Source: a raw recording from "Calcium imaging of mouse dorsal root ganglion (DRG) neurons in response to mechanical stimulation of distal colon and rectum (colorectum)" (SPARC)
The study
The authors keep mouse colorectum, spinal nerves and DRGs (T12 to S1) connected ex vivo in 32–34°C Krebs solution. They stimulate the colorectum mechanically (distension, mucosal shear), then chemically, to characterise its sensory neurons and map where they lie in the ganglia.

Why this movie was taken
It is one of many recordings, collected to detect responding neurons ganglion by ganglion; it was not chosen for what it shows and may be uneventful. It shows the L5 DRG of mouse 20200917 (saline group; sex and age not given). VGLUT2 sensory neurons express GCaMP6f, brighter when calcium rises. The stimulus, read from the file name, is graded colorectal distension (steps from 15 to 60 mmHg); onset times are not recorded. Only a small share of the neurons serve the colon. Left: widefield fluorescence, reduced in size. Right: the same field, aligned, showing each spot's rise over its baseline relative to its surroundings (black none, white 6%), lightly smoothed in space and time; it hides field-wide changes, and focus shifts, movement or debris can light it up. Rings or crescents there when tissue shifts are probably dust. The 175 frames are one in 7 of 1225, so brief events can be missed. No time stamps or scale; complete recordings in this series last about 30 to 35 s.

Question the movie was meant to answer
Do any neurons in this ganglion change calcium during colorectal distension, and if so, which, where and when?

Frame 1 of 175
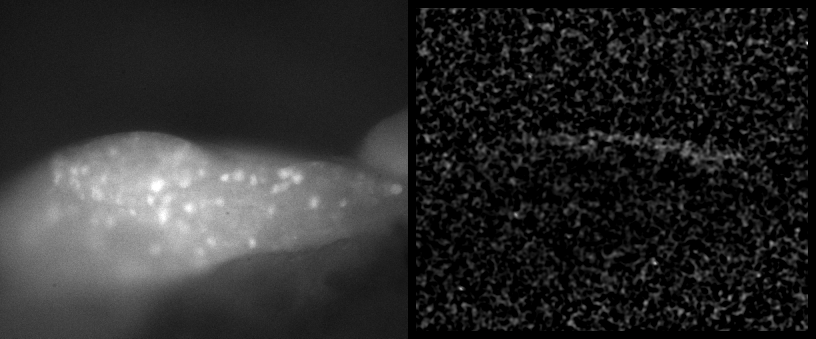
This L5 dorsal root ganglion houses the cell bodies of sensory neurons, whose single axon splits into one branch to the periphery and one to the spinal cord. When distension stretches the colorectal wall, mechanosensitive endings of colonic afferents depolarise and fire. Spikes travelling along the axon can invade the soma and open voltage-gated calcium channels, and GCaMP6f in the VGLUT2 neurons then brightens, rising in a fraction of a second and fading more slowly. Graded pressure tests which neurons are recruited and at what threshold: in other work some colonic afferents respond at low pressures, others only at noxious ones. Mouse L5 mainly serves the hindlimb, while colonic afferents cluster in thoracolumbar and lumbosacral ganglia, so few responders, or none, would be unsurprising.

The ganglion now appears to be at rest. Several dozen somata stand out along its length above a diffuse glow, probably from out-of-focus neurons and fibres; their steady brightness may reflect indicator expression, resting calcium, depth or poor health, and does not mark them as colonic. No soma shows a distinct rise over baseline. The faint band of change follows the ganglion's upper margin rather than any cell, so slight tissue movement explains it better than firing.

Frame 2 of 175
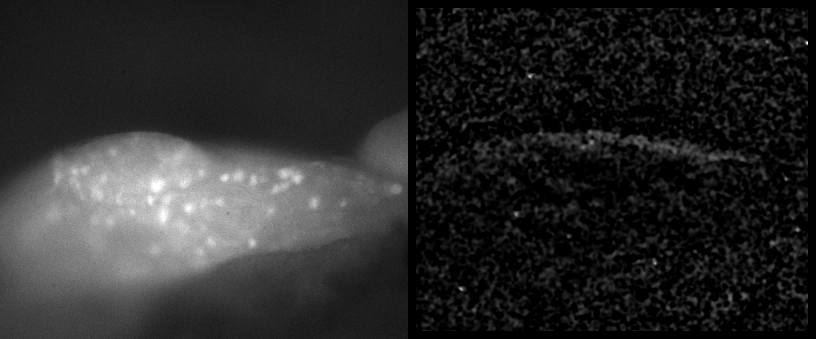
The ganglion's neurons stay at rest: over this interval, probably about a fifth of a second, no soma shows a distinct calcium rise. GCaMP6f can brighten detectably in that time after a burst of spikes, so neither a strong volley from the colorectum nor clear spontaneous firing has reached these cell bodies yet. Without onset times, this could mean that distension has not begun, or that it has begun without recruiting an L5 neuron.

The weak band along the ganglion's upper margin persists and looks more continuous, still following the tissue edge across many cell widths. That fits a small displacement of the ganglion relative to its baseline position, as noted before, better than neurons firing together. A few pinpoint signals are smaller than a soma, and some lie outside the ganglion, so they are not evidence of responding neurons.

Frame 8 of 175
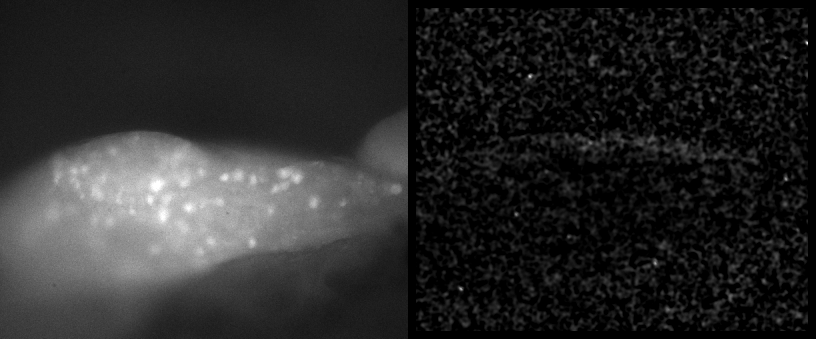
The L5 neurons remain quiet for roughly another second: no soma shows a calcium rise that builds and then decays. In DRG somata of a similar preparation, one spike usually lifts GCaMP6f by more than 3% and recovery takes one to two seconds (PMC6513768), so a burst in an in-focus colonic afferent should have left a cell-sized glow across several of these frames. Weak firing in deep or blurred somata, where the diffuse glow dilutes the change, could still go undetected. Either the colorectum is not yet distended, or the pressure so far has not driven a detectable neuron here.

The band along the ganglion's upper margin holds for most of the interval, then weakens along most of its length by the end. This joint fading, with no separate somata emerging within it, strengthens the case for the tissue settling back toward its baseline position. Respiration and heartbeat are absent ex vivo, so perfusion flow or a slight pull through the attached nerves is the probable cause.

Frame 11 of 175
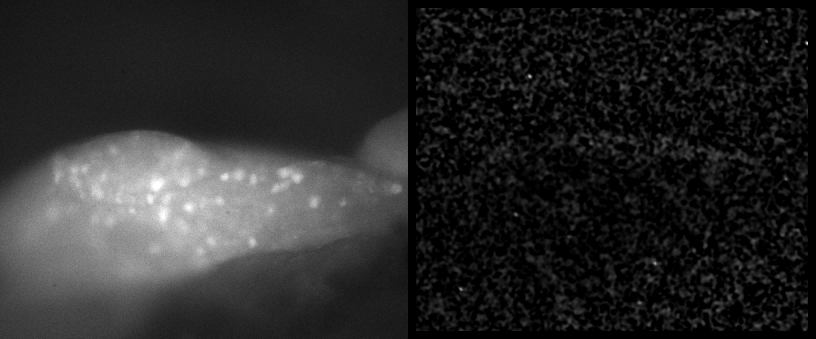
The L5 neurons stay at rest for roughly another half second. No soma shows a calcium rise, either among the brightest cells in the middle of the ganglion or in the chain of cells toward its narrow end. The persistent pinpoints stay fixed, remain smaller than a soma and lie partly outside the tissue, so they report no neuronal activity. Any drive from the colorectum is still too weak to detect here, or has not started.

The band along the ganglion's upper margin dims gradually to a faint, patchy trace. Its slow, shared decline over nearly two seconds, with no soma-shaped source, is unlike the separate rises and decays expected of individual spiking neurons. It fits the tissue drifting slowly, and a small contribution from GCaMP6f bleaching unevenly near the edge is also possible. This drift cannot be taken as a sign that distension has begun.

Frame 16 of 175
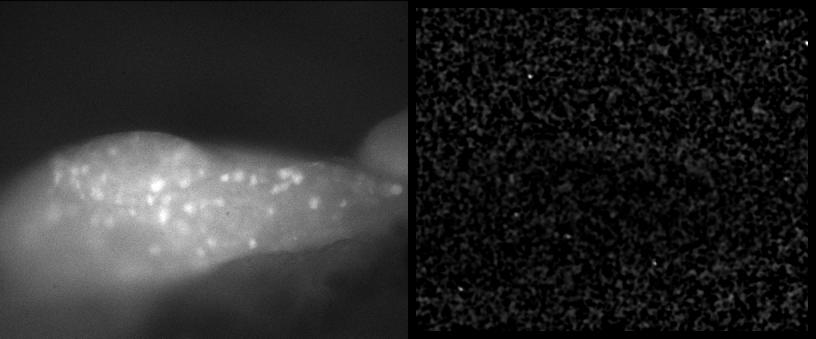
The L5 neurons remain quiet for about another second, with no soma-sized calcium rise in the bright central cells, the chain toward the narrow end or the dimmer cells below. A faint point appears within the lower ganglion in the last two frames, but it is much smaller than a soma, so it is not evidence of a neuron firing unless it grows to fill a cell body.

The band along the ganglion's upper margin continues to fade and is now barely distinguishable from the background flicker. It leaves no separate somata behind, as expected if the tissue has slowly settled toward its baseline position. The steady rest so far gives a useful reference for judging any later response, but it cannot show whether the colorectum is still undistended or is stretched without driving detectable L5 cells.

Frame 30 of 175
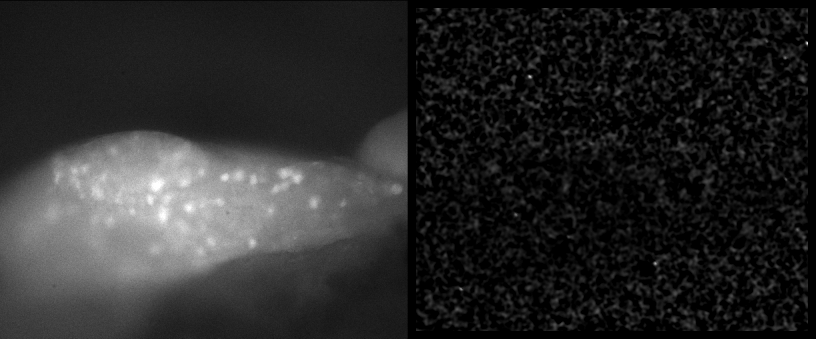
The L5 neurons remain essentially quiet for another two to three seconds, and none shows a calcium rise clear enough to count as a response. The nearest candidate is the brightest soma in the middle of the ganglion: a faint, roughly cell-sized glow appears there partway through and is gone within about a second. That duration would fit GCaMP6f reporting a few spikes, but the glow barely exceeds the flicker. A bright cell also gives a false rise when it shifts or refocuses slightly, so only a stronger or repeated rise in the same soma would suggest real firing.

The point in the lower ganglion has faded without growing to fill a cell body, so it was not a firing neuron. A weak trace briefly returns along part of the upper margin, probably a small tissue movement. Sustained drive from the colorectum is still not detectable here, and whether distension has begun remains unknown.

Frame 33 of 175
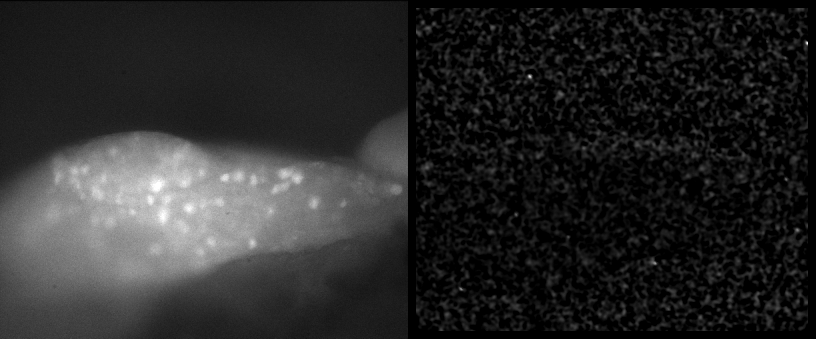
The L5 neurons stay silent for roughly another half second. The brightest central soma shows no repeat of its earlier faint glow, so that glow is still not supported as firing. The cluster of bright cells toward the narrow end shows no rise either and seems to sit at or slightly below its baseline, the opposite of what spike-driven calcium entry would produce.

The weak trace along the ganglion's upper margin returns over these frames, mainly toward the narrow end, as a diffuse strip with no separate somata in it. Its recurrence corrects my earlier reading of a one-way settling, and GCaMP6f bleaching alone cannot explain a signal that comes back. The tissue is more likely shifting slightly back and forth, perhaps with perfusion flow or a small pull through the attached nerves. Distension could supply such a pull, but without onset times that is a guess.

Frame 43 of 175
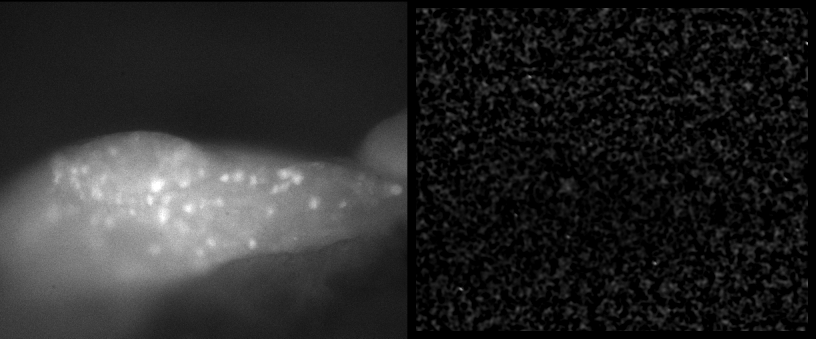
Most L5 neurons stay at rest for nearly two more seconds, but the brightest central soma shows a faint, roughly cell-sized glow again in the last frame. This partly meets the condition I set earlier, a repeat in the same cell. If it is real, a few spikes may have let calcium into this soma, but the glow barely exceeds the flicker and has no visible decay yet.

The trace along the ganglion's upper margin strengthens slightly at first, then shrinks to a small patch and is lost by the end. The glow appears just as this trace disappears, so the same back-and-forth movement could be bringing the bright cell into slightly better focus. A GCaMP6f rise that builds over the next few frames and then decays, with the tissue edge still quiet, would favour firing. For now there is no convincing colonic response, and distension onset remains unknown.

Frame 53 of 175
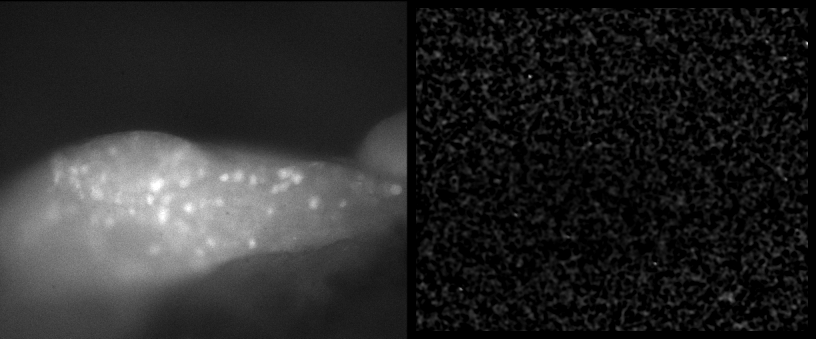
The L5 neurons stay at rest for about two more seconds, and the brightest central soma does not build on its faint glow. That glow is already lost in the flicker within about 0.4 s and does not return, although the ganglion's upper margin stays quiet. A volley strong enough to load the soma with calcium should have left GCaMP6f brighter for longer, so firing now looks less likely than flicker or a brief focus change. A single weak spike cannot be excluded.

No other soma shows a cell-sized rise, either in the chain toward the narrow end or in the dimmer cells below. A faint patch appears at the end in the dark tissue beyond the ganglion's lower edge, where no labelled somata are visible, so it probably reflects movement or noise. Nearly a third of the recording has now passed with no convincing recruitment, but without onset times this does not show that these neurons ignore distension.

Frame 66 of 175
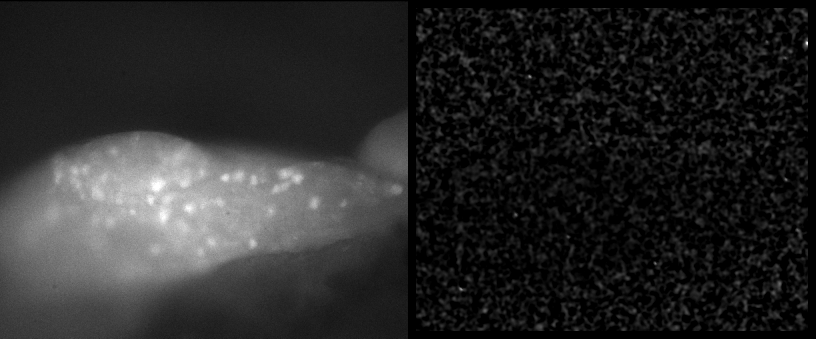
The L5 neurons stay at rest for roughly another two and a half seconds. No soma shows a calcium rise, and the brightest central cell gives no third glow, so its two earlier faint ones look still less like the start of sustained firing. The flicker is weakest over the brightly labelled part of the ganglion, so a modest GCaMP6f rise in an in-focus soma should be easier to pick out there than elsewhere. The silence of these cells is therefore fairly good evidence against strong bursts, though not against single spikes or firing in deep, blurred neurons.

The faint patch beyond the ganglion's lower edge vanishes almost at once, as noise or brief movement would, and the upper margin stays quiet, so the tissue is probably holding steady. Either the colorectum is not yet distended enough to drive these cells, or few or none of them serve it.

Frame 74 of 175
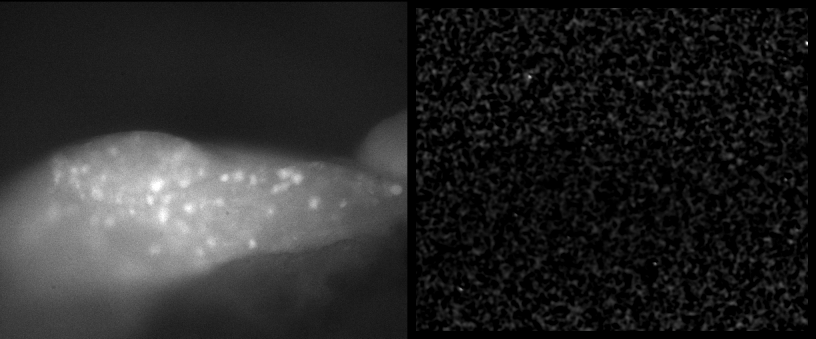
The L5 neurons stay at rest for another second and a half or so, and no soma shows a calcium rise, including the brightest central cell and the chain toward the narrow end. A faint strip returns along the ganglion's upper margin toward the narrow end, then is lost again within about a second. A calcium transient could last that long, so timing alone does not exclude firing. However, the strip follows the tissue edge, contains no separate cell bodies, and the well-labelled somata just below it do not brighten. A brief shift of the ganglion remains the better explanation, so the tissue is not holding as steady as I suggested last time.

These small shifts recur without any lasting cellular response. They could come from perfusion or from a pull on the nerves, and they do not mark distension onset. Colonic drive to these cells is still not detectable.

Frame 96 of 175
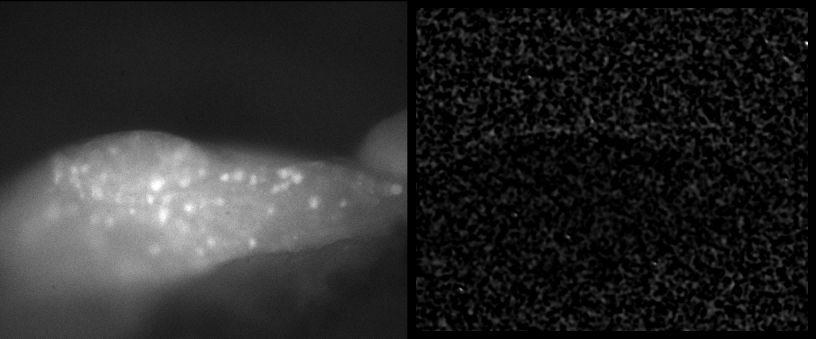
Most L5 neurons stay at rest for about four more seconds, but two somata need watching. The brightest central soma shows a third faint, roughly cell-sized glow about midway, gone within roughly 0.7 s either side. It comes while the ganglion's upper margin is quiet, but it is only about 1%. In a similar preparation one spike usually gives more than 3% in a DRG soma (PMC6513768), so even a single in-focus spike is doubtful. Such a bright soma is also where a tiny focus change or uneven light would show most.

A soma at the lower edge of the bright cluster toward the narrow end has begun to stand out from its surroundings by just under 1%. It has crept up slowly rather than switching on, with no separate rises and decays. Slow calcium loading, slower bleaching than its neighbours or focus drift could each produce such a creep, and spike bursts explain it poorly.

Near the end a faint strip returns along the upper margin, with a darker zone just inside it and no separate somata. That pairing fits a slight shift of the tissue edge. Colonic recruitment remains undetected past the halfway point.

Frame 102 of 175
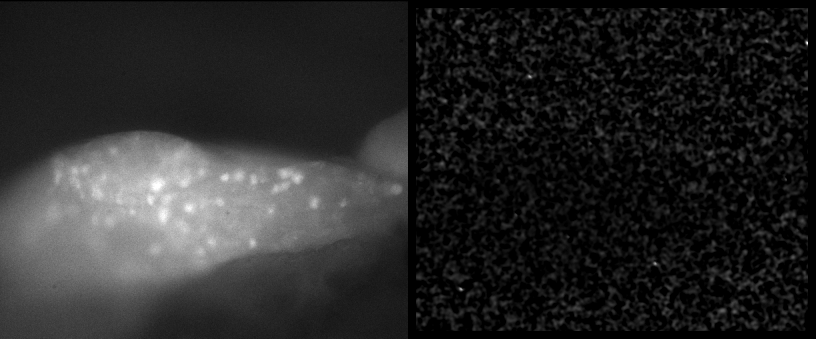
The L5 neurons show no new activity for roughly another second. The brightest central cell does not follow its third faint glow with another, and the cluster-edge soma keeps its slight excess over its surroundings without any burst. There is still no train of spikes loading a cell with calcium, as sustained distension-driven firing should.

The strip along the ganglion's upper margin breaks up and sinks into the flicker within about 0.4 s, and the darker zone just inside it becomes less distinct as well. The two fading together supports a brief tissue shift that has now reversed. One pinpoint brightens and then dims, but it lies in the bath above the ganglion, where there are no neurons. It keeps the same camera position in another recording of this ganglion, so it is a speck in the optics that shows as the image is realigned. The preparation moves a little while no neuron responds, so these small shifts are apparently not enough to excite the neurons detectably.

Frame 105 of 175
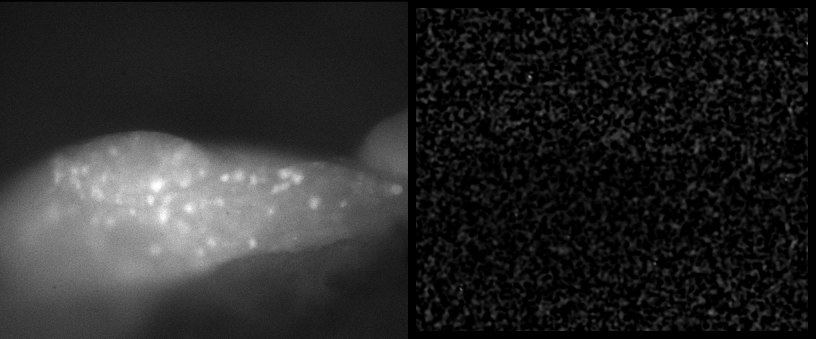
The L5 neurons show no new activity for roughly another half second. The brightest central cell is quiet, and the cluster-edge soma holds its small excess of about 1% without a burst, so there is still no sign of a colonic volley loading these cells with calcium.

A faint patch appears at the ganglion's upper margin, where the domed part meets the narrower part, and lasts through the last two frames. It is about soma-sized but lies on the tissue edge, where no labelled cell body is distinct, and it barely exceeds the flicker. A weak rise in a blurred neuron is possible, but a small shift fits better: the fixed pinpoints in the bath and below the ganglion dim or break up together by the end, as specks in the optics would when the image is realigned. A small speck near the narrow tip is too small and ragged to be a soma. Only a patch that grows and then decays would suggest firing.

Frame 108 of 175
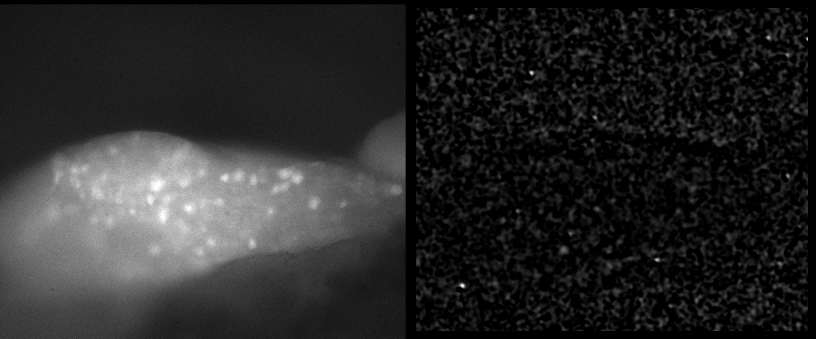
The preparation moves abruptly, and one L5 soma brightens with it. A faint, roughly soma-sized glow appears over a dim labelled cell body in the lower part of the ganglion and lasts through these three frames, about 0.4 s. The soma gains between one and two percent within one frame interval and then holds level, at the same frame in which the fixed specks in the optics jump, a dark line opens along the ganglion's upper margin and a streak marks its lower edge. Calcium entry in a single afferent would not be expected to coincide exactly with a shift of the whole tissue, so a change in position or focus is the best explanation. A few spikes starting at the same instant cannot be excluded.

A second recording of this ganglion at another focal level shows the same jump at the same frame, so the movement probably follows the stimulus protocol. A distension step tugging on the attached nerves would do this, but that is a guess.

The patch on the upper margin fades without growing. The brightest central cell stays at rest and the cluster-edge soma is unchanged, so no group of neurons is visibly recruited.

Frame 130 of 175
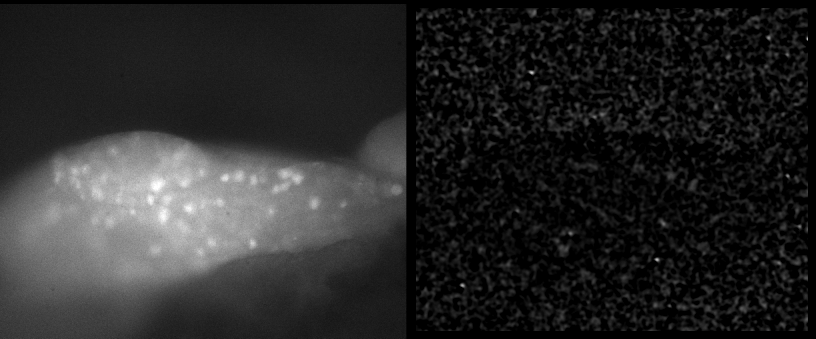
No L5 neuron shows a clear calcium transient in these four seconds, although two somata stay brighter than their surroundings. The dim lower soma keeps the glow it gained when the preparation jumped. It strengthens a little, then weakens toward the end as the dark line along the ganglion's upper margin blurs and the fixed specks dim. This shared timing favours a held displacement or focus change, although distension could both pull the tissue and drive the neuron. Slowly adapting colonic afferents do fire throughout steady distension in other work.

The soma at the edge of the bright cluster toward the narrow end becomes easier to see, rising from about 1% to 1.5% above its baseline. This continues the slow creep already under way before the jump, so it is not a new response. Its own fluorescence is nearly flat while the tissue around it bleaches, so part of the apparent rise may be unequal bleaching. Slow calcium loading that offsets bleaching is the alternative.

The brightest central soma stays quiet, so colonic recruitment is still unproven.

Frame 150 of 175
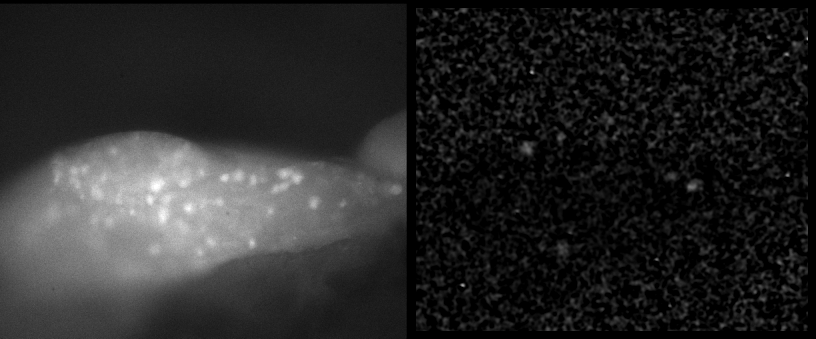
One L5 neuron in the domed part may be starting to take in calcium. A soma-sized glow there is faint midway, lost, then distinct in the last frame. It lies beside a dim labelled soma rather than on it, so the cell itself is barely distinguishable at rest. Weak firing that stops and restarts would fit, as would an afferent reaching its threshold, but one distinct frame is not enough to confirm it. A weaker glow lies near the margin, where tissue movement is a likely cause.

The cluster-edge soma climbs a little further, to nearly 2% above its baseline. It still shows no separate rises and decays, so a slow calcium load, slower bleaching or focus drift remain as likely as repeated spikes. The lower soma keeps a weak, nearly constant glow left from the earlier jump of the preparation.

The brightest central soma is quiet. Several faint glows strengthen together at the end, which either shared drive or a focus wobble could produce. They remain candidates, and the domed-part cell is the one whose time course most resembles firing.

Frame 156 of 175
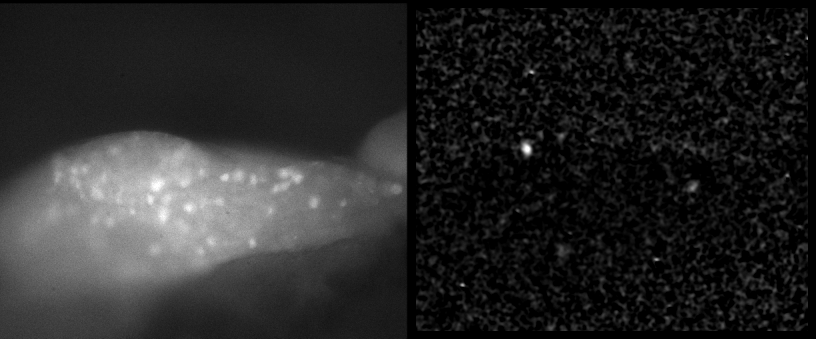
One L5 neuron is now very probably firing: a cell in the domed part takes in calcium and becomes the first convincing responder. It lies against a dim labelled soma but is a separate cell, barely visible at rest: its GCaMP6f brightens by about 8% while the centre of that labelled soma changes by less than 1%. The signal climbs in two steps over nearly a second, first to about 6% and then to about 9% relative to its surroundings, and has already dipped by the last frame. A single spike would rise once and then fade, so several spikes, probably accelerating, are opening its calcium channels. The rise fills a compact, soma-sized area with no matching dark side, and the ganglion's edge is quiet, so movement or refocusing explains it poorly.

The cluster-edge soma keeps its weaker, slowly growing glow, and those in the lower ganglion and near the upper margin stay faint. Late recruitment of a high-threshold colonic afferent would fit: in a similar preparation only 7 of 791 colorectal afferents lay in L5, and all seven were high-threshold (PMC6513768). Spontaneous firing remains possible without onset times.

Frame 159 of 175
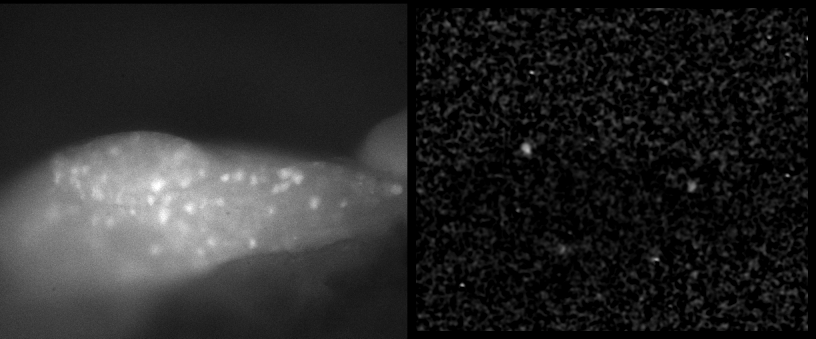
The firing of the domed-part neuron is now slowing or pausing, and its soma is clearing calcium. Its GCaMP6f signal falls steadily, from about 7% to about 5% over these frames, and remains cell-sized. In DRG somata of a similar preparation GCaMP6f takes one to two seconds to return to baseline (PMC6513768), so this pace fits less spike-driven calcium entry while pumps move calcium out of the cell or into internal stores. A few continuing spikes could be slowing the fall. A rise, a peak and a decay have now been seen in this one cell while the ganglion's edge stays quiet, which strengthens the case for real activity.

The cluster-edge soma does not fall with it but holds its weaker glow, and the lower soma stays faint. Their separate time courses argue further against a shared focus wobble, though slow drift could still explain these two steadier glows. The domed-part afferent may be adapting to a held pressure, responding to its release, or ending a spontaneous burst; without stimulus times these cannot be separated.

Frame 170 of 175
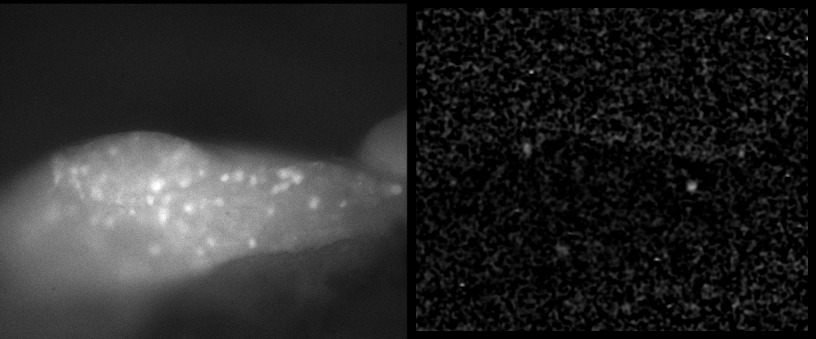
The domed-part neuron fires again after a pause. Its soma dims to about 3%, then GCaMP6f jumps to a second compact peak of about 9% within roughly half a second, nearly as high as the first. Most of that gain is lost in the next 0.4 s. About a second after the peak a small third rise, of two to three percent, interrupts the fall before the soma fades to a faint glow. A fast rise and slower decay, repeated in one cell, fit a fresh spike burst opening calcium channels, followed by calcium clearance. The third rise is about the size expected of one spike, though it only modestly exceeds the noise. The elevated glow between peaks suggests that clearance was incomplete or a few spikes continued. Bursting could follow pressure steps or gut contractions, or be spontaneous.

The cluster-edge soma does not share these peaks and is slightly brighter at the end, continuing its slow climb. A dark zone reappears over the bright cells beside it with a faint strip along the upper margin, so a tissue shift may contribute. The lower soma stays faint, so only one neuron is convincingly active.

